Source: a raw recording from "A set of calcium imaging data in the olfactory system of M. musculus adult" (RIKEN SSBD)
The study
In vivo two-photon GCaMP imaging at several levels of the adult mouse olfactory system, comparing activity during nasal airflow and during odors at several dilutions.

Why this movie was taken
It is one trial of a concentration series with amyl acetate and ethyl hexanoate. The label 'Ehx8100' is read as ethyl hexanoate 1:8100. The mouse is tracheotomized, with artificial sniffing (one cycle per 0.6 s, inferred). GCaMP3 (brighter when calcium rises) is in olfactory bulb mitral/tufted cells, probably their dendrites in glomeruli (inferred). Both panels show the same 509 x 24 µm strip, 0.66 µm per displayed pixel. Top: fluorescence, fixed contrast, lightly smoothed. Bottom: dF/F against the 48-53 s mean, 4 µm blur: black no change, red +30%, yellow +80%, white +150% or more, blue -25%, cyan -50%. Detector offset is not subtracted. 207 frames, 0.106 s apart (each the mean of 3 scans), cover 48.0-69.8 s of a 73 s recording. Odor times are not recorded; onset near 55 s is inferred from other trials and unconfirmed here. Motion and bleaching are uncorrected. The trial was not chosen for its content and may be uneventful.

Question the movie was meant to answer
Does fluorescence in the strip change around the presumed odor period or with the sniff cycle, and if so where, when and in which direction?

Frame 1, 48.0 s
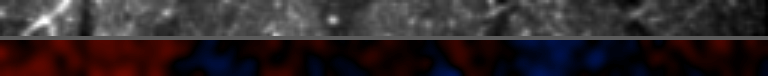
The strip probably crosses several glomeruli of the olfactory bulb, where mitral and tufted cells spread their apical dendrites to receive sensory axons. From other work, each glomerulus pools input from neurons expressing one odorant receptor, and local interneurons shape that input with inhibition. Excited dendrites admit calcium through voltage-gated channels and NMDA receptors, so GCaMP3 brightens; inhibition can lower it below its resting level. Airflow alone can also drive sensory neurons, partly through their mechanical sensitivity, so sniffing may impose a rhythm before any odor arrives. The trial asks whether dilute ethyl hexanoate adds to, suppresses or leaves unchanged that activity, and in which glomeruli.

The tissue is now in its presumed pre-odor state. GCaMP3 fills a fine, mottled neuropil, with a brighter oblique process near one end that is probably a thick dendrite; the dark gaps are probably vessels or unlabelled cells. The neuropil around that process and for roughly 100 µm beyond it sits modestly above its baseline mean, while patches farther along lie slightly below. This could be one phase of sniff-driven activity, spontaneous firing, or small tissue movement and noise; a single frame cannot separate them.

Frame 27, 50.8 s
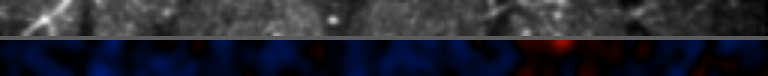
The mitral/tufted dendrites are already paced by the artificial sniff before any odor response. Dendrites around the thick process pulse at 48.5, 49.2, 49.8 and 50.4 s, about 0.6 s apart, swinging only some 7-9% either side of baseline. Nasal airflow probably excites mechanically sensitive sensory neurons on each cycle, as respiration does in other work (PMC8007577), and calcium clears between pulses. Weaker pulses of about 3-5% reach the 60-240 µm neuropil and the 245-345 µm neuropil, with small timing differences between domains, as expected if each glomerulus receives its own sensory input. The bead in the dark gap does not pulse and the tissue does not shift sideways with the sniff, so movement is a poor explanation.

Neuropil around 345-405 µm has no clear sniff rhythm. It starts slightly low, rises once to about +8% at 50.3 s together with the thick process, then fades more slowly over 0.4 s and leaves a small beaded focus at 50.8 s. This is probably brief spontaneous input rather than a sniff pulse.

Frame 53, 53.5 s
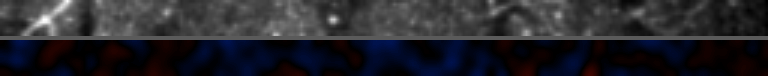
The mitral/tufted dendrites are still in their presumed pre-odor state, keeping a steady sniff-paced rhythm. Near the thick process, the dendrites peak at 51.0, 51.5, 52.2, 52.8 and 53.4 s and fall between peaks, each swing about 5-8% around baseline. The regular spacing fits airflow exciting sensory axons once per cycle, followed by calcium clearance.

The glomerular domains do not all take every pulse. The neuropil at 60-117 µm misses the 51.0 s pulse, sinks to about -11% at 51.3-51.4 s, and pulses clearly again at 52.9 s. Weaker sensory input or local inhibition on those cycles could explain this, and it shows that the rhythm is not one uniform movement of the tissue.

At 52.1-52.2 s most of the strip rises a few percent together, consistent with one sniff reaching several glomeruli. Neuropil beyond 440 µm, including a thin oblique process, peaks at about 6% at 52.7 s while the thick process is only recovering, so its input or spontaneous activity runs on a slightly different schedule. The beaded focus near 370 µm is gone by 51.2 s. No glomerular region shows a sustained response.

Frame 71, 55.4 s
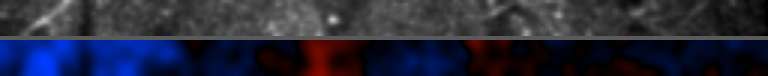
The mitral/tufted dendrites near the thick process miss a sniff pulse and fall into a held low, the first change at the presumed odor onset. Until 54.6 s they still pulse on the 0.6 s cycle. They then fall from 54.9 s to about -15% by 55.0-55.1 s and stay there through 55.4 s, with no peak at 55.2 s where one was due. The neuropil at 60-117 µm falls with them to about -11 to -13%.

Odor-recruited inhibition probably silences tonically active dendrites and lets their calcium clear. The side branch fades in step with its parent process and the surrounding neuropil, while the isolated bead keeps its brightness, so lower dendritic calcium explains the change better than a shift in depth. In four amyl acetate trials of this same strip, both regions fall at the same moment, which supports a stimulus-locked event. The rest of the strip also lacks a clear pulse at 55.2 s, so a brief airflow change as the odor line opens could contribute.

Neuropil at 205-240 µm, in and beside the dark gap, rises from 55.0 s to about 8% and holds. It rises at the same time in the other trials, so this is probably early, odor-locked excitation, perhaps partly from just outside the focal plane.

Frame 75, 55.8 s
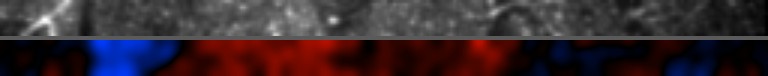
The mitral/tufted dendrites now separate into domains. Neuropil about 60-117 µm along, just beyond the dark gap, stays at about -13 to -15%, with a core near -18%, while dendrites around the thick process recover from about -18% at 55.5 s to baseline at 55.8 s and the side branch brightens with them. Neuropil from about 120 to 340 µm rises, first beside the early 205-240 µm focus and then on both sides within about 0.2 s. By 55.8 s it reaches about 11-16% at 120-210 µm and 8% at 245-330 µm.

This is the first pulse after the one missed near 55.2 s, and it comes roughly a tenth of a second later than the earlier rhythm predicts. Airflow-driven input, now probably carrying odor, would explain a later and larger pulse on this side of the strip. The low patch used to pulse with its neighbours. Its failure to do so, with a border near 120 µm, fits a glomerulus held down by interneurons while its neighbours are excited. The thick process escapes within one sniff, so its suppression is weaker or shorter. Whether the patch's low outlasts further sniffs is the useful test.

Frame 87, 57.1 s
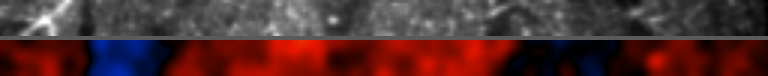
The mitral/tufted dendrites now keep opposing, sustained states on top of the sniff rhythm, making an odor response more likely than before. Neuropil about 60-117 µm along has stayed below baseline since 55.0 s, through roughly three inferred sniffs, easing from about -13% to -7% by 57.1 s. Dendrites around the thick process, across the dark gap, swing freely: low at 56.0-56.3 s, about +8% at 56.5 s, near or below baseline at 56.7-56.9 s, then about +11% at 57.1 s. Periglomerular or short-axon-cell inhibition could hold the low glomerulus down, as could reduced sensory input; its slow easing suggests that this restraint is weakening.

From about 120 to 340 µm, the neuropil also peaks at 56.5 and 57.1 s, one inferred cycle apart. Its core near 180-210 µm stays about 12% above baseline even between peaks and reaches roughly 24% at 57.1 s, while 245-330 µm reaches about 20%. Odor-strengthened input is therefore probably outlasting each sniff. Beyond 410 µm, a focus near 430 µm appears at 56.5 s and persists at about 10%, possibly a later-recruited domain.

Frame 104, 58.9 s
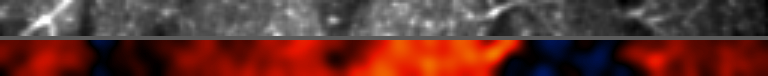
The mitral/tufted dendrites about 245-345 µm along now respond most strongly, with successive sniff-spaced peaks at 57.1, 57.7, 58.3 and 58.9 s climbing from roughly 20% to 29%, 30% and 37%, and falling between them without reaching baseline. Odor-driven input probably adds calcium at each sniff faster than it clears. GCaMP3's decay would add to that build-up. The 180-210 µm neuropil across the dark gap pulses too but gains little, from 24% to 30% at 58.3 s and back to 24%, so the strongest activity has moved away from the earlier core, perhaps to another glomerulus with different input.

The 60-117 µm patch reaches baseline at 57.7 and 58.9 s and sinks to about -5 to -9% between sniffs. These small pulses keep nearly the same timing as its neighbours, on a mean that has risen from about -13% just after odor onset. The suppression is therefore waning, perhaps because inhibition adapts or excitation partly overcomes it.

The thick process also grows from peaks of about 11% to 17-18%, and its side branch brightens and fades with it, as expected when one dendrite gains and loses calcium.

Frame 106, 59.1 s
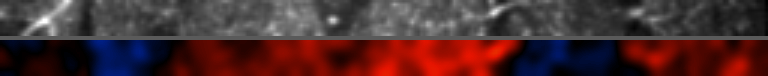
The mitral/tufted dendrites are between sniffs, and their calcium signal falls to a different floor in each domain. From 58.9 to 59.1 s the thick process drops from roughly +15% to baseline, the 60-117 µm patch from about +3% to -6%, and the 245-345 µm neuropil from about 37% to 23%. Falls of about 9-14 points from such different levels suggest a shared sniff-paced pulse riding on domain-specific states: odor-driven excitation at 245-345 µm and weak residual suppression at 60-117 µm.

Losing much of a pulse in 0.2 s is compatible with GCaMP3, whose signal halved in about 0.19 s after short spike trains in cortical slices (PMC3465963), so calcium clearance alone could produce the fall. The side branch dims along with the thick process, as its own calcium should. The neuropil near 430 and 490 µm falls only a few points, so input there probably lasts longer.

Neuropil about 345-405 µm stays within a few percent of baseline, no lower than before odor. It is simply unresponsive to this odor so far, and needs no inhibition to explain it.

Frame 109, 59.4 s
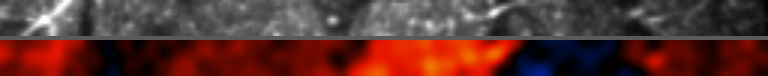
The mitral/tufted dendrites enter another sniff pulse, close to the time expected from the inferred 0.6 s cycle. Most domains reach a low near 59.2 s. The 245-345 µm neuropil then climbs from roughly 23% to 35% by 59.4 s, while dendrites around the thick process rise from baseline to about 20%. The strongest domain only regains its 58.9 s level, so its sniff-by-sniff growth may be slowing as odor-driven calcium entry approaches balance with clearance.

The 60-117 µm patch joins the pulse weakly, rising from about -6% to +3%, slightly behind its neighbours. Delayed input or residual inhibition could hold it back, but the lag is close to one frame. The 120-210 µm neuropil gains little and is now well below its 58.3 s peak, so its drive is weakening while that of the strongest domain holds. Neuropil at 345-405 µm does not join, staying near -4%, so the pulse belongs to particular glomeruli and is not common to all the tissue.

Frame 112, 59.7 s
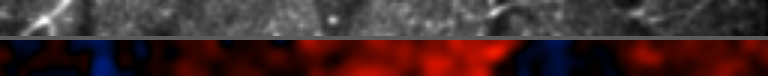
The mitral/tufted dendrites let this sniff pulse decay over about half an inferred cycle, as sensory drive probably wanes and calcium clears. Dendrites around the thick process fall steadily from about 20% at 59.4 s to baseline at 59.7 s. The 245-345 µm neuropil holds near 35% until 59.5 s, then drops to about 19%. That floor is no higher than the 59.2 s trough, so the build-up has probably levelled off, with odor-driven entry and clearance nearly balanced on each sniff.

The 60-117 µm patch peaks slightly above baseline at 59.5 s, about one frame after its neighbours, then returns to baseline or just below, lowest beside the dark gap. Little is left of its earlier suppression at this sniff phase. The focus near 430 µm falls little, so input there may last longer. The 120-210 µm neuropil drops to about 5%, its lowest since the odor response began in earnest, which suggests that its sensory drive is adapting or being curbed while the strongest domain's is not.

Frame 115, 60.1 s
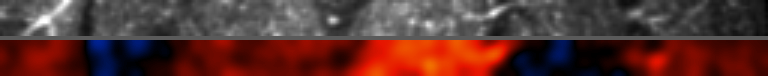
The mitral/tufted dendrites receive another sniff pulse on schedule, and the formerly suppressed domain joins it late and weakly. At the 59.9 s trough the thick process is at baseline, while the 245-345 µm neuropil still holds about 20%. By 60.1 s these have risen to roughly 13% and 36%, about one inferred cycle after the previous peak. The strongest domain peaks as high as before, so its odor-driven calcium has reached a plateau.

The 60-117 µm patch sinks to about -5% at 59.9 s and is still near -3% at 60.0 s, when its neighbours are already rising; it only approaches baseline after 60.1 s. The low covers a glomerulus-sized region but is shallow, so weaker or slightly later sensory input could explain it as well as inhibition. The 120-210 µm neuropil recovers from about 6% to 13%, taking this sniff more fully than the last one. Neuropil at 345-405 µm remains within a few percent of baseline.

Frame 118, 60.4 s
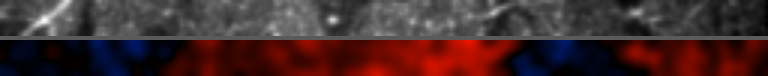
The mitral/tufted dendrites let the sniff pulse fade over half an inferred cycle, and the domains fade to different extents. From 60.1 to 60.4 s, dendrites around the thick process fall steadily from about +13% to baseline, while the 245-345 µm neuropil falls from about 36% to 19%, with its highest remaining signal at about 270-325 µm. That floor matches the previous troughs, so odor-driven calcium still looks near a plateau rather than building.

Neuropil at 120-210 µm stays near +10% with only a small fall, and the focus near 430 µm peaks later, at 60.2-60.3 s, before easing. Longer-lasting or later input there could fill the gap between sniffs. Such uneven decay fits separate glomerular inputs better than a shift of the whole tissue.

The 60-117 µm patch touches baseline at 60.2-60.3 s, about a tenth of a second after its neighbours peak, then slips to about -3%. The 345-405 µm neuropil stays near -3 to -4%, too small a difference from its pre-odor level to call inhibition.

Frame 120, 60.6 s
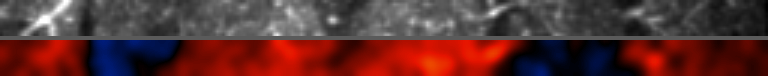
The mitral/tufted dendrites begin the next sniff pulse, and the formerly suppressed domain fails to join. From 60.4 to 60.6 s, dendrites around the thick process climb from baseline to roughly +16%, the 120-175 µm neuropil from about 8% to 17%, the 180-210 µm neuropil from 11% to 25%, and the 245-345 µm neuropil from 19% to 27% and still rising, strongest near 285 µm. This falls about where the inferred 0.6 s cycle predicts, at levels similar to recent pulses, so the odor-driven plateau appears to hold.

The 60-117 µm patch stays at about -3 to -5% throughout, with a core near -7%. It has usually pulsed slightly after its neighbours, so this sniff may still be to come there, or fast feedforward inhibition from periglomerular cells may be cancelling a weak excitation. The effect is small, and one pulse cannot separate these. The 180-210 µm domain takes its largest pulse since 58.3 s, so its earlier decline was not lasting adaptation. The 345-405 µm neuropil stays within a few percent of baseline.

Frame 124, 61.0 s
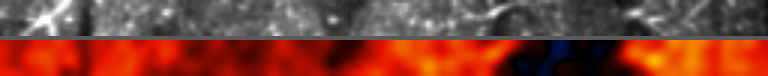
The mitral/tufted dendrites break from their recent pattern as weak or suppressed domains switch on together, about half an inferred cycle after the last peak. Neuropil beyond 410 µm goes first, from roughly 20% at 60.8 s to 32% at 60.9 s and over 40% at 61.0 s. The 60-117 µm patch then swings from about -3% at 60.8 s through +8% to +30% at 61.0 s, joined by dendrites around the thick process, which climb from 9% to 30%.

These dendrites can therefore be strongly excited, so the odor had been restraining them or failing to drive them. Odor offset is the likeliest trigger: in four amyl acetate trials of this same strip, the thick process and the patch are released from suppression at the same moment, about 6 s after onset. Rebound or disinhibition could follow as interneurons fall silent; juxtaglomerular interneurons include cells signalling odor onset and offset in other work (PMC3578271). A sensory off-burst or an airflow change as the odor line closes is also possible.

The 120-210 µm domain has not yet joined, the 245-345 µm domain rises to about 37%, and 345-405 µm stays at baseline, so the recruitment is selective. The isolated bead stays steady while the dendrites brighten, as calcium entry rather than refocusing would predict.

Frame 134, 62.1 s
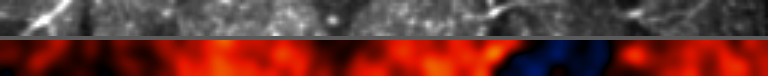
The mitral/tufted dendrites turn the late recruitment into a sequence of domain-specific peaks, then the newly recruited domains fade. The thick process and the 60-117 µm patch reach roughly 50% at 61.2 s, as 245-345 µm gives its largest pulse yet, about 52%, on the expected sniff phase. The patch stays above 20% until 61.9 s, longer than one inferred cycle, then falls to about 9% by 62.1 s. This fits a transient off-response, from sensory input, disinhibition or rebound firing, better than a single sniff pulse, with GCaMP3 decay stretching its fall.

The 120-210 µm neuropil joins late, climbing to about 39% by 61.8 s and still near 29% when the patch has faded. Delayed input or altered lateral inhibition could explain the shift. Beyond 410 µm, activity holds near 40% until 61.5 s, then halves by 62.1 s, while 345-405 µm stays at baseline throughout.

The 245-345 µm domain falls to about 25% at 61.7 s and pulses again to 36% at 61.9 s, so sniff-driven input to it continues after the surge. The side branch fades with the thick process, as the dendrite's calcium clears.

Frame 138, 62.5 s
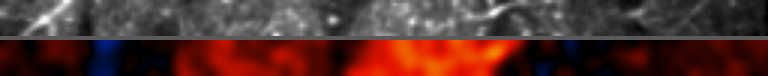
The mitral/tufted dendrites lose their late recruitment, and the strongest domain keeps its sniff-paced response. The 245-345 µm neuropil climbs from about 30% at 62.1 s to 39% by 62.4 s, near the expected sniff phase, and stays near 36% at 62.5 s. If odor ended with the surge near 61 s, as the matching timing in the amyl acetate trials of this strip suggests, this is an after-response, perhaps driven by odor lingering in the nose or by prolonged sensory firing.

Neuropil beyond 410 µm fades steadily from about 20% to 6%, and the 120-210 µm domain from about 29% to 16%, neither showing a clear sniff pulse. Sensory input to these glomeruli has probably waned, leaving calcium to clear. The far oblique process stays visible, so defocus is unlikely.

The thick process still takes a pulse, about 15% at 62.3 s, then drops to 5%. The 60-117 µm patch falls to baseline, with its part nearest the dark gap about 5% below, as its off-response ends. The 345-405 µm neuropil rises only to about 4%, within its pre-odor range.

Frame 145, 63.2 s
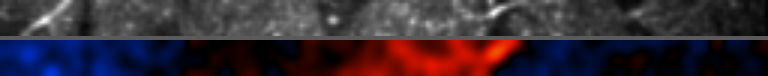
The mitral/tufted dendrites now confine their calcium response mostly to the strongest glomerular domain, as sensory drive elsewhere probably wanes. The 245-345 µm neuropil falls from about 36% to 23% by 62.7-62.8 s, rises to 29% at 63.0 s on the expected sniff phase, then declines to about 20%. Its oblique process near 330 µm stays among the brightest. The 120-210 µm domain decays without a clear pulse from about 16% to 1%, and neuropil beyond 410 µm slips to baseline.

Dendrites around the thick process and the 60-117 µm patch dip together to about -7% at 62.7 s, approach baseline at 63.0 s, then fall to about -11% and -7% at 63.2 s. The two regions, which differed during the odor period, now share one sniff pulse around a lower mean, so the patch's earlier restraint was not a fixed property. Weaker excitation or lingering inhibition could explain the undershoot after their strong response.

The 345-405 µm neuropil remains within a few percent of baseline, giving no sign of inhibition from either neighbour.

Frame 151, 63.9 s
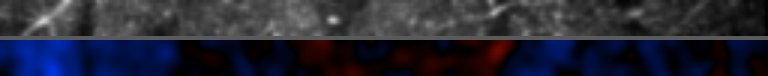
The mitral/tufted dendrites of the strongest domain now lose most of their remaining calcium signal. The 245-345 µm neuropil falls from about 20% at 63.2 s to 2% at 63.9 s, pausing near 15% at 63.5-63.6 s, where the next sniff pulse was due. Its oblique process near 330 µm fades last. The decay fits GCaMP3 following calcium down as sensory drive ends. In the amyl acetate trials of this strip, odor appears to end near 61 s, so this may be a weak after-response dying out rather than the odor offset itself; odor washout or receptor adaptation could set its end.

Sniffing apparently continues: dendrites around the thick process rise from about -12% at 63.3 s to -3% at 63.6 s, then return to about -13%. This separates a persisting airflow-driven rhythm from the domain-specific excitation. The 60-117 µm patch peaks near baseline at 63.7 s and falls about a tenth of a second after the thick process, so its slight delay returns.

The lowered mean near the thick process could reflect lingering inhibition or reduced tonic firing. Neuropil beyond 345 µm is down only 2-5%, so bleaching across the strip can explain little of it.

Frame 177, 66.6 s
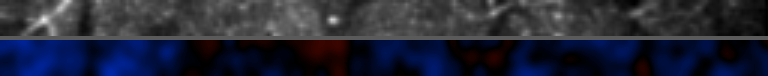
The mitral/tufted dendrites of the strongest domain give two last weak pulses, then lose their raised calcium altogether. The 245-345 µm neuropil recovers from about 2% at 63.9 s to 11% at 64.2 s and 7% at 64.8 s, on the sniff cycle, again brightest along its oblique process. Residual sensory drive was therefore still reaching this glomerulus. From 65.2 s the domain is at baseline or a few percent below. At 66.6 s, three inferred cycles after 64.8 s, it is about 3% low, so sniff phase alone cannot explain the loss; odor washout or adaptation could.

Dendrites around the thick process keep pulsing with each sniff about a lower mean, between about -17% and -7%, with peaks at 64.7, 65.4, 65.9 and 66.5 s. The 60-117 µm patch follows in step at about -7 to -15%. The repeated rebounds show that sniffing still reaches these dendrites. Because other domains are down only a few percent, bleaching is a poor explanation for the lowered mean; lingering inhibition or reduced tonic firing after the strong response is more likely.

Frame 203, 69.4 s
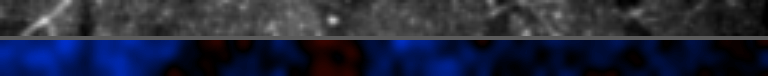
The mitral/tufted dendrites have settled into a post-response state, with a weak sniff rhythm but no renewed domain-specific excitation. The formerly strongest domain, 245-345 µm, drifts about 2-10% below baseline with pulses of only 2-3%. Odor-driven input has therefore probably ended, though the odor's end is unrecorded.

Dendrites around the thick process still rise and fall each cycle, with peaks of about -4 to -7% at 67.2, 67.7, 68.3 and 69.1 s and troughs of about -13 to -16% between them. The 60-117 µm patch now follows almost in step, approaching baseline at 68.4 s and sinking to about -11% at 69.4 s. Airflow-driven sensory input would produce this, at a little over half its pre-odor strength. The side branch brightens and dims with the process while the isolated bead does not, as expected from calcium rather than movement.

The small differences at 305-380 µm and in the dark gap at 200-240 µm stay within about 3%, so they show no further glomerular input. The lower mean near the thick process has eased slightly since 66 s, which suggests slow recovery from inhibition or from reduced tonic firing rather than progressive bleaching.

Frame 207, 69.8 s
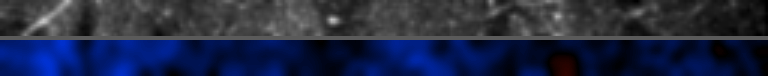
The mitral/tufted dendrites stay in their post-response state, with a weak sniff pulse and no renewed excitation. Dendrites around the thick process ease from about -13% at 69.4 s to -9% at 69.5-69.6 s, where the sniff cycle predicts a peak, then sink to -14% by 69.8 s; the 60-117 µm patch follows from -11% to -7% and back to -12%. The 245-345 µm domain stays about 6-9% low without a clear pulse, so its sensory drive has not returned. Other changes, in the dark gap and near 370 µm, are within flicker.

Over the trial, excitation concentrated at 245-345 µm from about 56 to 64 s is the best evidence of an odor response. Suppression at the thick process and the 60-117 µm patch begins near 55 s, and their strong release comes near 61 s. Both moments match the amyl acetate trials of this strip, so they probably mark odor onset and offset. Lateral movement is under 0.3 µm and the bead stays steady, so calcium explains these changes better than movement, though odor and airflow times remain unrecorded.

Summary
Olfactory bulb mitral/tufted dendrites receive sensory input in glomeruli, while interneurons restrain them; GCaMP3 reports the resulting calcium. Until 54.6 s, most domains pulse with the artificial sniff at 0.6 s, by about 7% either side of baseline near the thick process and less elsewhere. From 54.9-55.1 s, the thick process and the 60-117 µm patch fall to about -11 to -15% and the pulse due at 55.2 s is missing, while 205-240 µm rises. The thick process recovers by 55.8 s; the patch stays low, then eases toward baseline by about 59 s. Neuropil at 120-340 µm rises with each sniff from 55.7 s, and the 245-345 µm domain becomes strongest, building to 37% at 58.9 s and holding a plateau. At 60.9-61.2 s, neuropil beyond 410 µm, then the patch and thick process, surge to about 40-50%; 120-210 µm follows by 61.8 s. These fade by about 63 s. The strongest domain pulses on, falls to 2% at 63.9 s, and is at baseline from 65 s. At the end the thick process and patch are about 12-14% low and other domains 2-9% low.

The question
Yes. The 245-345 µm domain rises from about 55.7 s to 64.8 s, most strongly at 57-63 s. Decreases occur at the thick process (55.0-55.7 s) and at 60-117 µm (55 to about 58 s); 345-405 µm stays within a few percent of baseline. A sniff rhythm of 0.6 s is clear before, during and after the response, but absent at 345-405 µm. In four amyl acetate trials of this strip, the thick process and patch fall at the same moment near 55 s and are released near 61 s, so these times probably mark odor onset and offset. Lateral movement is under 0.3 µm, and the side branch brightens and fades with its parent dendrite while the isolated bead stays steady, so movement is unlikely to cause the main changes. Odor, valve and airflow times are unrecorded, and this is one trial without a blank; a flow change as the odor line opens or closes could contribute.

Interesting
1. The 60-117 µm patch switches from about -3% at 60.8 s to 50% at 61.2 s, and three other domains surge with or just after it. The shared release time in other trials makes an odor-offset response likely; whether it comes from disinhibition, rebound, sensory off-firing or a flow change is unknown. Vary odor duration, record airflow, include blank valve switches, image sensory axon terminals, and block GABA receptors locally.

2. The strongest domain builds over several sniffs, plateaus, and goes on responding for about 3 s after the presumed offset, while the 180-210 µm neuropil grows little. Neighbouring glomeruli may differ in receptor sensitivity, adaptation or odor clearance. I am moderately confident. Test with recorded sniff timing, varied sniff rates, more dilutions and a faster indicator.

3. The suppression at odor onset is shared with amyl acetate but lasts one sniff at the thick process and several at the patch, and in both it gives way here while in the amyl acetate trials it persists until release. Inhibition may be broadly recruited and then overcome by odor-specific input. Confidence is moderate. Repeat with blanks and silence periglomerular cells.

